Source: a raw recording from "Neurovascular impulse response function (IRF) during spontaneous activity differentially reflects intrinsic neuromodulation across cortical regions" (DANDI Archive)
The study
The authors use widefield imaging of dorsal cortex in awake, head-fixed mice to ask whether the coupling between neuronal activity and haemodynamics depends on neuromodulation. Pupil, whisking and body movement track arousal.

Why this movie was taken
It is one of many resting-state recordings, with no stimulus, and was not chosen for what it shows. Female Thy1-jRGECO1a mouse Thy1_332 has windows over both hemispheres and EEG electrodes. Three panels show the same field, anterior up: left, population neuronal calcium (jRGECO1a); middle, norepinephrine (GRAB-NE sensor); right, total haemoglobin from reflectance (blood volume; dilating vessels brighten). Brighter means above that pixel's clip median, darker below; outside the exposed cortex is black. The clip covers 54 s in 181 frames, 0.3 s apart. Calcium uses every 3rd original frame; the others every 6th, with one interpolated between. Pupil diameter peaks at 8-10 s, is smallest at about 40-46 s, then grows; body movement is highest from 48 s. Single cells are not resolved. Images are smoothed; fluorescence is corrected for haemoglobin absorption, but vessel artefacts can remain, and motion and bleaching were not further corrected. Spatial scale is not recorded; the picture may be rotated or mirrored.

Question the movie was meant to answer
How do calcium, norepinephrine and blood volume vary over space and time during spontaneous activity, and how do they relate to each other and to arousal?

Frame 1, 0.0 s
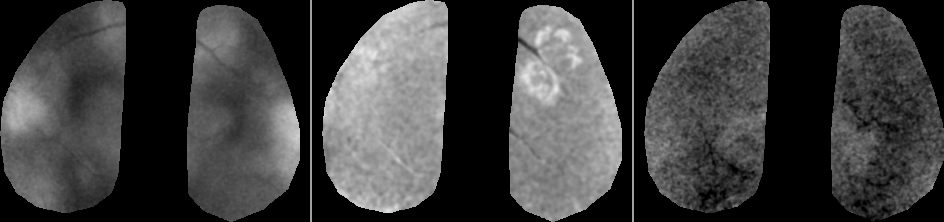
This is the dorsal cortex of an awake mouse, where neurons, neuromodulatory axons and blood vessels interact. jRGECO1a in Thy1-expressing excitatory neurons reports pooled calcium, roughly local spiking plus dendritic and axonal activity. GRAB-NE reports norepinephrine, known from other work to come from locus coeruleus axons that branch across the cortex and fire more with arousal. Active neurons and their neighbours normally signal arterioles to dilate within a second or two, raising total haemoglobin, while norepinephrine can constrict them. The recording asks how these influences combine as arousal drifts without a stimulus.

At this moment neuronal activity is focal and bilateral: calcium is above its median in matching lateral patches, probably somatosensory cortex, while most other cortex is below it. Such symmetry fits callosal or shared thalamic drive. Norepinephrine is moderately raised and far more uniform, as expected of diffuse release, although uncorrected bleaching could inflate this early level; the bright rings in one anterior hemisphere are probably artefact. Blood volume is low almost everywhere and branching surface vessels stand out darkest, so they may hold less blood than usual, although a small shift of the brain can also darken a vessel. The lateral calcium patches have no clear counterpart in blood volume, though one frame cannot separate delay from weak coupling.

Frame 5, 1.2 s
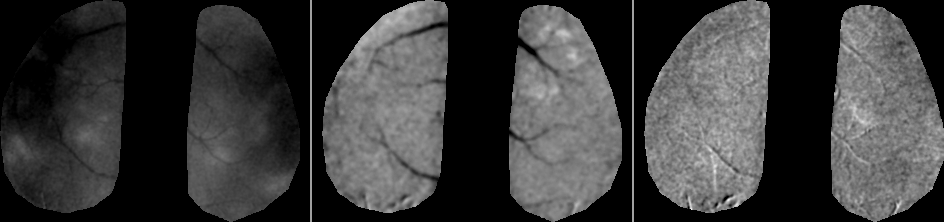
Cortical neurons fall quiet across both hemispheres while blood volume rises. The lateral calcium patches fade to near their median by 0.3 s as activity becomes stronger in medial frontal cortex, clearest in one hemisphere. By 0.6 s calcium has dropped together in lateral and anterolateral cortex on both sides, to about 5-7% below median, leaving weak, roughly matched posteromedial patches. A fall this fast is probably a synchronous loss of spiking, close to the limit set by jRGECO1a's decay.

Total haemoglobin climbs steadily over the same second, and some branches that were dark become bright, which fits arterioles dilating. The opposite directions probably reflect vascular delay: vessels may be answering the activity at the start or before the clip. The rise spreads well beyond the lateral patches, so a brain-wide vascular drive is also possible.

Norepinephrine eases slightly and stays diffuse, so relief of constriction remains only a guess. Paired bright and dark vessel edges suggest small brain motion, so single branches are weak evidence of calibre.

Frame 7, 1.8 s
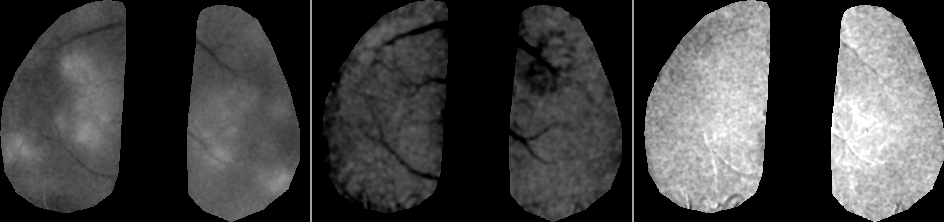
Cortical neurons come out of their brief lull in patches while the vessels keep dilating. In one hemisphere, jRGECO1a calcium returns most strongly in a frontal patch, a medial parietal patch and a posterolateral patch; the other hemisphere recovers more weakly but has a strong posterolateral focus. These roughly paired sites suggest shared drive through callosal or thalamic connections, unequally expressed.

Total haemoglobin rises almost everywhere, but about twice as far in medial parietal cortex on both sides as laterally, where neurons had fallen quietest half a second to a second earlier. Local activity is therefore already shaping the pattern of filling, on top of a drive shared by the whole cortex.

GRAB-NE now falls steeply and broadly. Reduced norepinephrine could remove constriction, but the sensor has eased since the start while blood rose, so this movie does not show which came first. A fall of over 2% in 0.6 s is fast for a signal that, after evoked release in brain slices, decays over seconds (PMC10272411), so something besides norepinephrine clearance probably contributes. The anterior rings turning from bright to dark supports calling them artefact.

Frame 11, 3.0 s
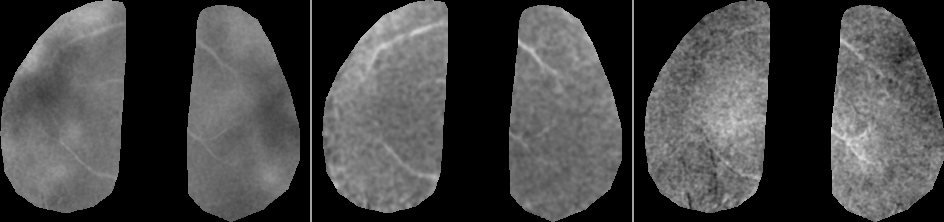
Blood volume stops rising and falls back, while cortical activity shifts again. In one hemisphere, the jRGECO1a patches merge by 2.1 s into a strong lateral parietal focus, then fade. Lateral cortex falls quiet there by 2.7 s and in the other hemisphere by 3.0 s, while frontal activity rises at the anterior edge of the first. This again looks like roughly paired networks taking turns.

Total haemoglobin stays high to 2.4 s, then drops widely, least in medial parietal cortex on both sides. Recent calcium activity there probably sustains local dilation, whereas frontal activity without a blood rise could reflect vascular delay. So broad a fall suggests a global component as well.

GRAB-NE recovers diffusely as blood volume falls, which could mean constriction, but interpolation hides their order. Vessels also flip from dark to bright in GRAB-NE, strengthening the suspicion that residual haemoglobin absorption or motion exaggerated the earlier norepinephrine drop.

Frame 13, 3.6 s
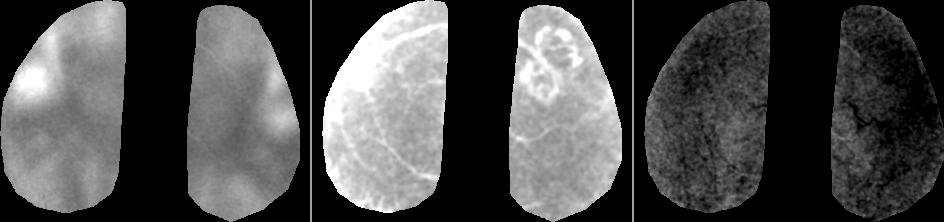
Cortical neurons in lateral cortex swing from quiet to active on both sides. jRGECO1a calcium is still falling in one lateral region at 3.3 s, then surges there and in the opposite anterolateral cortex by 3.6 s. This near-matched rebound within 0.3 s favours shared thalamic or callosal drive, probably through sensorimotor networks.

Total haemoglobin meanwhile drops below its median almost everywhere, most deeply in lateral and anterolateral cortex and least medially. One surface branch turns sharply dark, which fits an artery narrowing. Vessels are probably still answering the preceding lateral quiet, since the calcium surge is too recent to have dilated them.

GRAB-NE rises across both hemispheres, most along the anterolateral edge of one. Its rise and the blood fall both began between 2.4 and 3.0 s and have moved together since, so sampling every 0.6 s cannot show norepinephrine leading. A burst of locus coeruleus release could constrict vessels and be linked to the neuronal surge, but constriction would be expected to trail release rather than coincide with it. Vessels and the suspect rings brighten too, so motion or residual haemoglobin absorption may inflate the rise there.

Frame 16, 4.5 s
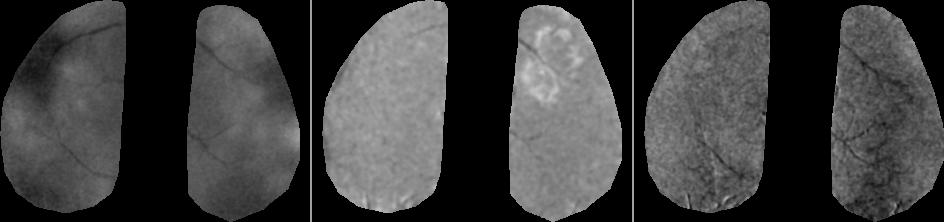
Cortical neurons fall quiet in a roughly symmetrical sequence that runs from back to front. jRGECO1a calcium drops first in posterior cortex on both sides at 3.9 s, while the lateral surge weakens into a band along the anterolateral edge. Lateral cortex then darkens by 4.2 s, leaving frontal and anterolateral activity, and anterolateral cortex darkens by 4.5 s as posterior cortex partly recovers. This could be a travelling wave of synchronous silence or paired networks switching off in turn.

Total haemoglobin stays at its trough in both hemispheres until 4.2 s; the broad recovery at 4.5 s is an interpolated value, and it is no larger in the hemisphere with the stronger surge. A delay of up to about a second would fit dilation after that surge, but its spread into quiet posterior cortex again suggests a global drive, and several surface branches remain dark.

GRAB-NE likewise holds its high level to 4.2 s and only then gives way diffusely, consistent with norepinephrine clearing and constriction relaxing. Because it turns at the same moment as blood, which of them changed first, and whether both share an outside cause, stay open.

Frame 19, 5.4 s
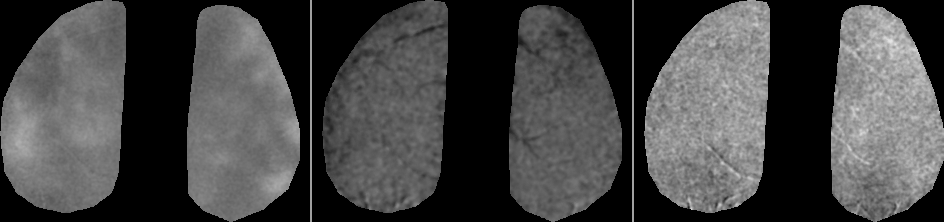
Cortical neurons come out of their silence after the vessels have already begun refilling, so this dilation cannot be a reply to the new activity. By 4.8 s total haemoglobin has jumped across frontal and lateral cortex while jRGECO1a calcium is still mostly low. The lateral surge at 3.6 s, about a second earlier, is a plausible cause, probably with a global drive. Posterior cortex fills last, and surface branches there turn bright by 5.4 s, as dilating arteries would.

Calcium recovers broadly on both sides by 5.1 s, but the lateral regions are out of step: one is active at 4.8 s while its opposite falls quiet, recovering only near its edge by 5.4 s. Shared drive therefore does not keep the hemispheres locked together.

GRAB-NE falls about 3.5% everywhere between 4.2 and 4.8 s, then stays low. Norepinephrine clearance could help vessels relax, but this drop looks faster than clearance and sensor unbinding alone would allow. Residual haemoglobin absorption can explain the darkened vessels, but probably not the whole fall: in one mouse carrying a sensor mutated not to respond to norepinephrine, larger blood swings barely moved the fluorescence. Motion, or breathing aliased by sparse sampling, remains possible.

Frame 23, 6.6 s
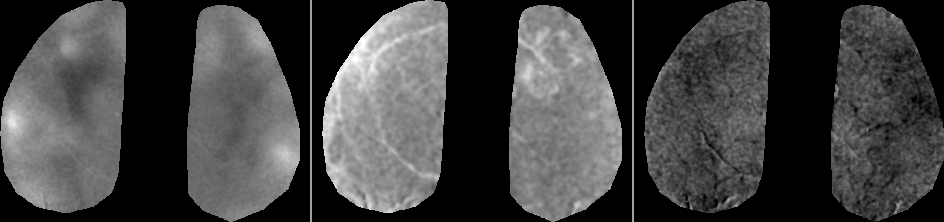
Cortical neurons fire a brief, nearly synchronous burst on both sides while the vessels are already emptying. Paired anterolateral patches of jRGECO1a calcium appear at 5.7 s and give way to quiet there by 6.0 s. Lateral and anterolateral cortex then surges at 6.3 s and shrinks by 6.6 s to a small lateral focus in each hemisphere. The matching dip and rebound favour shared thalamic or callosal drive, so the hemispheres have realigned.

Total haemoglobin starts falling by 5.7 s, deepest posteriorly, before this burst, then drops almost everywhere. Vessels may be answering the silence at 4.2-4.8 s, but the breadth suggests global constriction too.

GRAB-NE rises steadily, most along one anterolateral edge. Locus coeruleus release could both constrict vessels and precede the pupil peak at 8-10 s, although vessels and rings brighten, so absorption may inflate it. This repeats the 3.6 s pattern about 3 s later, hinting at a recurring cycle, but breathing aliased by sparse sampling could mimic that rhythm in blood volume and GRAB-NE.

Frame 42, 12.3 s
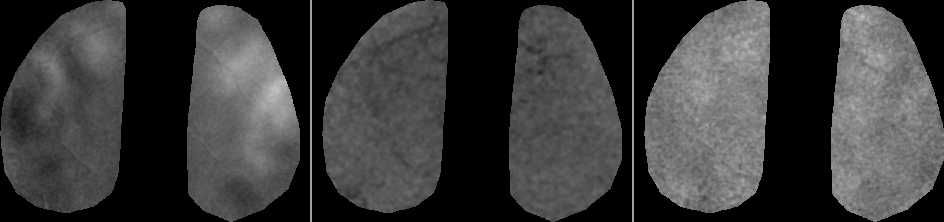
Cortical networks keep alternating in paired patches, then the hemispheres diverge, while blood volume swings largely as one. jRGECO1a calcium moves from posterolateral cortex on both sides at 7.5 s, through a broad rise at 8.1-8.4 s, to strong lateral patches at 9.6 s, and most cortex falls quiet by 10.2 s. At 12.3 s one hemisphere is active laterally and anterolaterally while the other's lateral cortex is about 3% below median. Total haemoglobin is equal over both but only slightly above its median, and the divergence is under half a second old, so vessels have had no time to answer it and this says little about coupling. Earlier, at 8.4 and 10.2 s, the parts of cortex holding most blood were those active about a second before.

GRAB-NE swings from near its median at 8.4 s to high at 9.6 s and slightly low by 12.3 s. Averaged over the swings, it stays raised while the pupil grows to its peak and eases as the pupil starts to shrink. In other work noradrenergic axons lead small pupil dilations by about a second (PMC5105162). At 9.6 s it is highest anteriorly, where blood volume is lowest. Norepinephrine-driven constriction could explain this, but so could imperfect haemoglobin correction. The blood trough at 9.6 s fits the suggested 3 s cycle, but later swings are smaller and irregular.

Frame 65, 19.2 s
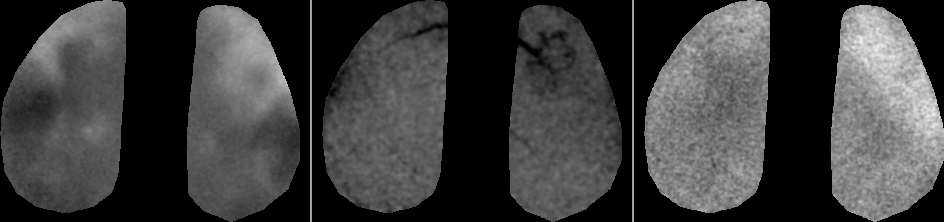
Sustained neuronal activity now leaves the largest regional imprint on blood volume so far, on top of the global swings. By 13.5 s anterolateral cortex falls quiet on both sides while jRGECO1a calcium curves around the lateral regions, and a brief paired anterolateral burst follows at 14.4 s. Paired lateral patches, probably somatosensory cortex, then stay strongly active from about 15.3 to 16.8 s and flicker again at 18.0 s.

At 16.8-17.4 s total haemoglobin peaks at about 2 uM over one lateral patch and stays low in the quiet anterolateral cortex ahead of it, as local arteriole dilation would predict. The other hemisphere gains only about half as much, although its neurons were as active, so coupling differs between the sides. By 19.2 s lateral neurons fall quiet and anterolateral calcium recovers, yet blood remains high along the lateral-to-frontal margin, fitting delayed dilation. A train of bursts probably sums into a large response.

GRAB-NE stays below its median almost throughout, lowest near 15.6 and 18.0 s, while blood volume over the whole cortex stays raised from about 14 s. Lower norepinephrine fits the shrinking pupil and could permit this sustained dilation; residual haemoglobin absorption may contribute along vessels and anterolateral edges, where dimming is strongest.

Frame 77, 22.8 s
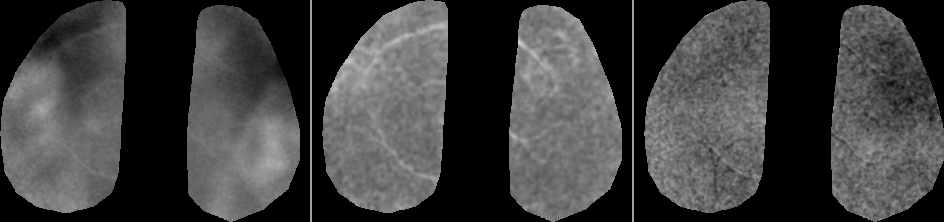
Local neuronal activity again shapes blood volume, now during a broad vascular collapse. Anterolateral neurons lose most of their activity after 19.2 s, apart from small foci, and by 21.0 s jRGECO1a calcium is strong in medial and posterior cortex on both sides, with anterolateral cortex quiet. Total haemoglobin follows later: it stays high anterolaterally until 21.0 s, then its peak shifts to posterolateral cortex by 21.6 s as frontal levels fade. This roughly fits dilation trailing the calcium pattern by about a second.

By 22.8 s neurons surge in paired lateral patches, yet blood volume drops almost everywhere within 0.6 s. The fall is deepest in anterolateral cortex, most clearly in one hemisphere, and milder near the lateral patches. Local quiet probably deepens a global constriction.

GRAB-NE, lowest anteriorly until 20.4 s, partly recovers, dips at 22.2 s, then rises abruptly as blood falls. A norepinephrine burst could drive that constriction, but the two change within the same 0.6 s, which is quick for a vessel to answer release. Vessels switching from dark to bright show that motion or residual haemoglobin absorption also contributes, at least along vessels.

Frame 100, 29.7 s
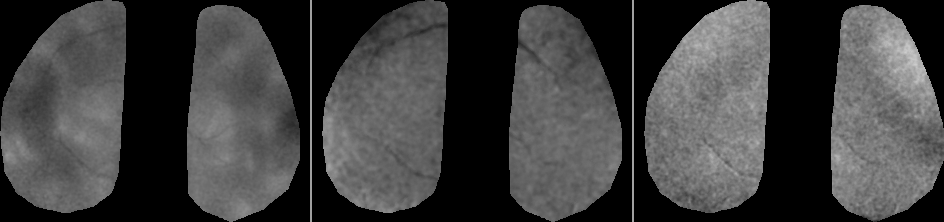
Local neuronal activity now probably drives individual arteries. Anterolateral neurons fall deeply silent on both sides by 24.0 s, and total haemoglobin is still low there in one hemisphere at 25.2 s. By then jRGECO1a calcium has rebounded, in a frontal-to-parietal band in that hemisphere and a frontal patch in the other. At 26.4 s a branching surface tree over the band brightens sharply, to about 1 uM above the tissue around it, so its arteries have probably dilated about a second after the neurons fired. The response is one-sided, although both hemispheres were active. The branches fade by 27.3 s and are dark at 28.5 s, suggesting constriction past baseline.

The sequence repeats: anterolateral calcium surges at 28.5 s, and blood volume is high there by 29.7 s, while laterally, where neurons were quiet, it stays low.

GRAB-NE falls diffusely to 27.3 s, rises at 28.5 s, then eases, so norepinephrine cannot account for such local dilation. It shows no matching dark tree at 26.4 s, so residual absorption is not uniform; the vessels that do flip may reflect motion.

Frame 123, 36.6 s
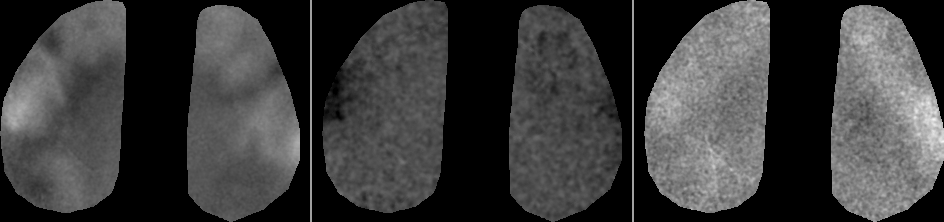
Neuronal activity now steers where blood goes within a global swing. Blood volume first rises everywhere at 30.0 s and collapses by 31.2 s, with no matching cortex-wide change in calcium, then stays low until 33.6 s. Lateral neurons surge on one side at 31.8-32.4 s, and anterolateral cortex falls silent at 33.6 s. Anterolateral jRGECO1a activity then returns on both sides by 33.9-34.2 s as blood rises broadly. By 35.4 s blood has withdrawn posteromedially but stays high anterolaterally, as local dilation lagging about a second predicts.

Lateral neurons on both sides fire a very strong, brief burst at 35.1 s and again at 36.0-36.3 s. Lateral blood climbs from 36.0 s, about 0.9 s after the first burst, and by 36.6 s is nearly twice as high in one hemisphere as in the other, the same side that responded more strongly earlier.

GRAB-NE is raised around 31-33 s, dips, recovers partly, then falls by 36.6 s. Lower norepinephrine fits the shrinking pupil and could permit dilation, but the lateral minima overlie the blood peaks, so residual absorption may contribute there.

At 30.9 s vessels brighten in all three signals, implicating motion. A posteromedial tree brightens only in haemoglobin at 34.2 and 36.6 s, better evidence of dilation, though neurons beneath are not strongly active.

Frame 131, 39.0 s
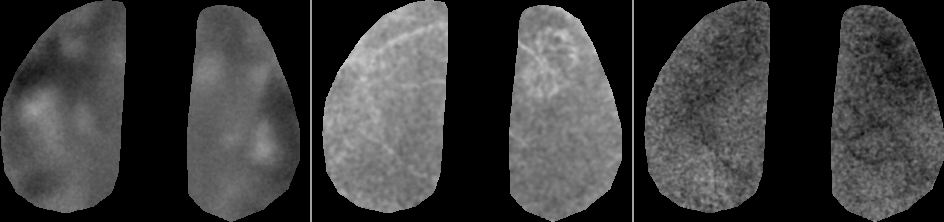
Blood volume follows neuronal quiet into a broad collapse. Lateral neurons fall below their median on both sides by 36.9 s, yet total haemoglobin goes on rising to a peak at 37.2 s, about 2 uM laterally in one hemisphere, as outlasting dilation after the 36.3 s burst would predict. Anterolateral jRGECO1a calcium then falls very low, most deeply in one hemisphere at 37.8 s, while posterolateral neurons surge in the other. Blood volume drains from 37.8 s to its minimum at 38.4 s and ends lowest in frontal and anterolateral cortex, roughly a second after neurons there went quiet. Its fall elsewhere, even near the paired lateral patches active at 38.1-39.0 s, again suggests a global constriction.

GRAB-NE falls further as the drain begins, is still near its median when blood reaches its minimum, and is high only at 39.0 s. Norepinephrine therefore did not start this collapse, and the two signals are not simple mirrors, which also argues against residual absorption as their only link. With the pupil near its minimum, arousal is low. From 37.8 s vessels appear in all three signals, implicating motion, although a medial network still dark in haemoglobin at 39.0 s could be constricted arteries.

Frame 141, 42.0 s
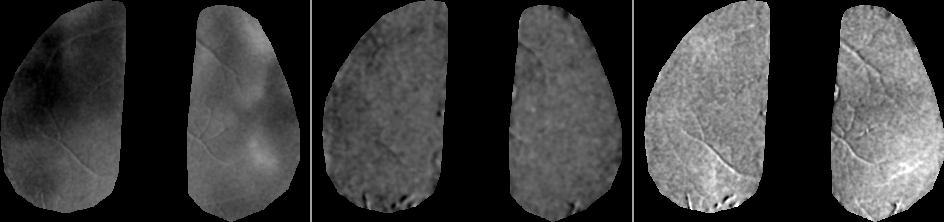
Local neuronal activity again sets where blood rises first, before a global rise covers the map. With anterolateral cortex still quiet, lateral neurons surge strongly on both sides at 40.5 s, and by 41.1 s jRGECO1a calcium splits into paired anterolateral and posterolateral foci. Total haemoglobin recovers posteriorly from 39.6 s, before this surge, but by 41.1-41.4 s is highest laterally and posterolaterally in one hemisphere and low in the quiet cortex ahead. A branch there brightens only in haemoglobin, suggesting arterial dilation. The other hemisphere's similar surge leaves a weaker local imprint, so coupling is again unequal.

At 42.0 s neurons in that second hemisphere fall deeply quiet anteriorly and laterally, 4-6% below median, while the first stays nearer its median with a few active foci; blood is high almost everywhere. The quiet is too recent to have changed the vessels, so delayed dilation and a global drive probably combine.

GRAB-NE drops by 39.6 s, lingers anteriorly where blood is low, reaches its minimum at 41.4 s and has begun to recover by 42.0 s even though blood is still rising. Low norepinephrine fits the small pupil and could permit dilation, but here the signals move the same way; vessel and edge outlines at 42.0 s suggest motion.

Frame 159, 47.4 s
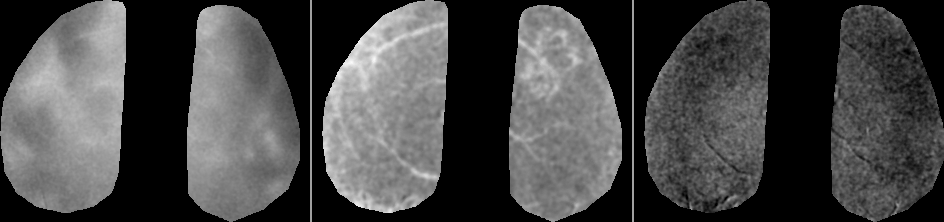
Cortex keeps swinging sharply while arousal is lowest, then activity rises broadly as the pupil begins to grow. Paired lateral regions surge very strongly at 44.7 s, although one was deeply quiet at 43.8 s, but the bilateral burst lasts no more than about half a second. Anterolateral neurons recover briefly at 45.0 s and then fall deeply quiet on both sides at 45.3-45.6 s. At 47.4 s jRGECO1a calcium is broadly raised and more even; one such moment cannot show a lasting change of state.

Total haemoglobin is lowest medially at 43.8 s, then recovers diffusely. After the lateral surge, blood rises by about 0.5 uM over one lateral region at 45.6 s and hardly at all over the other. A small response is what so brief a burst should give, so it does not show that coupling has weakened; the side with the smaller response is the one that responded less at 17 and 36 s.

GRAB-NE, low from 45.0 to 46.8 s, is high everywhere by 47.4 s as blood volume collapses, most deeply anterolaterally. Pupil growth makes a locus coeruleus burst, and hence constriction, more credible here than earlier. Bright vessels and rings suggest motion or absorption adds to it, although at 43.8 s blood and GRAB-NE were both low, so the signals are not strict mirrors.

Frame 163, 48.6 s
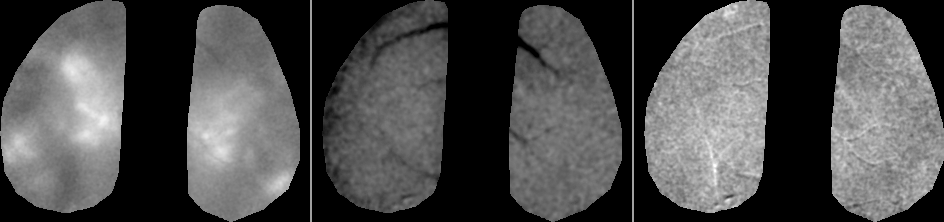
Cortical neurons fire a strong, partly paired burst as the animal becomes most active. jRGECO1a calcium drops across both hemispheres by 47.7 s, ending the brief even activity, then surges at 48.3 s in medial frontal-to-parietal cortex and in smaller lateral or posterolateral foci. By 48.6 s it is strongest medially in one hemisphere, probably over motor and limb somatosensory areas engaged by movement.

Total haemoglobin starts recovering by 48.0 s, before this burst, and is high almost everywhere by 48.6 s, without yet matching the calcium patches, which are too young to have dilated vessels. A global drive probably dominates, while a posterior branching tree that brightens only in haemoglobin suggests arterial dilation.

GRAB-NE falls everywhere as movement begins, so the rise at 47.4 s was brief; a short locus coeruleus burst ahead of movement is possible, as noradrenergic axons in other work rise before walking (PMC5105162). An anterior vessel turns very dark there while brightening in haemoglobin, so residual absorption probably exaggerates the fall along vessels.

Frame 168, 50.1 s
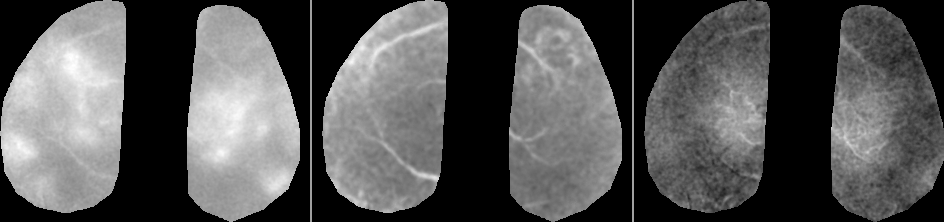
The neuronal burst now probably drives local dilation on both sides, which outlasts a wider loss of blood. Medial jRGECO1a calcium strengthens at 48.9 s, and by 49.2 s total haemoglobin is raised over medial parietal cortex in each hemisphere, within about a second of the neurons firing. Fine branches brighten there too, but some bright lines lie on large vessels that also show in calcium, so the rise of the tissue itself is the safer evidence. The active lateral and posterolateral foci still lack a clear blood counterpart.

Calcium then spreads and evens out, staying 4-6% above median to 50.1 s. This fits sustained activation during movement, and unlike earlier surges it does not collapse within a second.

From 49.8 s blood drains frontally and laterally, although many neurons there are active, while the medial islands persist. GRAB-NE rises broadly over the same period, most anteriorly and least medially. Movement and the growing pupil make norepinephrine-driven constriction, overridden medially by local dilation, plausible; imperfect haemoglobin correction could add to this complementary pattern. Large vessels outlined in all three signals suggest motion.

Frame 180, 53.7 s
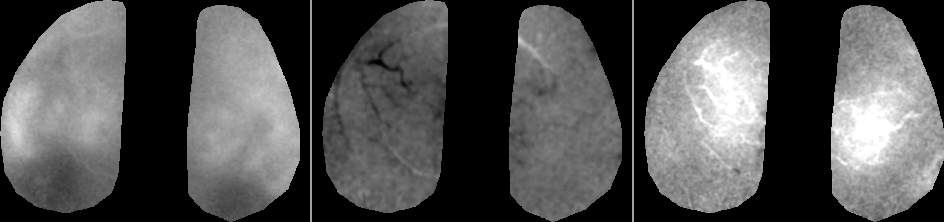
Neurons probably drive the clearest local blood response of the clip as the mouse moves. Calcium stays 4% or more above median from 50.4 s across the cortex, the longest activation of the clip, and medial frontal-to-parietal jRGECO1a surges on both sides from 52.2 to 52.8 s, while blood volume is still low and its earlier medial islands have faded. Winding branches over these regions start to pull ahead of the tissue around them at 52.8 s, and by 53.4 s both branches and tissue have filled, as expected if surface arteries dilate slightly before finer vessels. Blood rises by over 1 uM elsewhere too, even posteriorly where neurons have fallen silent by 53.7 s, so a global drive adds to it.

At 52.8 s a separate tree converging on the midline stays dark, probably veins, although motion also sharpens it.

GRAB-NE is high from 50.4 s and stays so to 52.8 s, its longest raised period, while the pupil and movement increase. This fits movement-related release and could explain the low blood volume meanwhile. It then falls about 3% by 53.4 s as blood refills. Dark branches in one hemisphere match the dilated arteries, so residual absorption contributes at least there.

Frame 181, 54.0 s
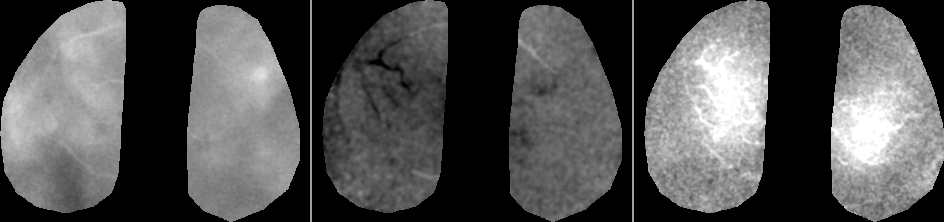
Blood vessels hold the local response after the neurons that probably triggered it have quietened from their surge. jRGECO1a calcium is now only moderate over the medial regions, yet total haemoglobin stays very high there on both sides, in branches and surrounding tissue alike. The response has reached a plateau rather than still spreading: tissue beside the branches is no fuller than at 53.4 s. This fits dilation of arteries and finer vessels outlasting the neuronal burst by a second or so.

Posterior neurons meanwhile recover, almost fully in one hemisphere but leaving a narrowing quiet strip in the other, whose lateral focus weakens. A small anterolateral focus appears only in the first, so the hemispheres again diverge. Thin vessel lines sharpening in calcium suggest motion, not neuronal firing.

GRAB-NE stays low and diffuse despite the late movement, so constriction has probably eased. In other work noradrenergic activity likewise decays after walking begins while the pupil stays large (PMC5105162). Dark arteries persist in one hemisphere, but the equally strong blood island opposite leaves little imprint, so residual absorption is uneven and may not explain the whole fall. Within this clip, local neuronal drive and global vascular swings coexist; norepinephrine's part remains unresolved.

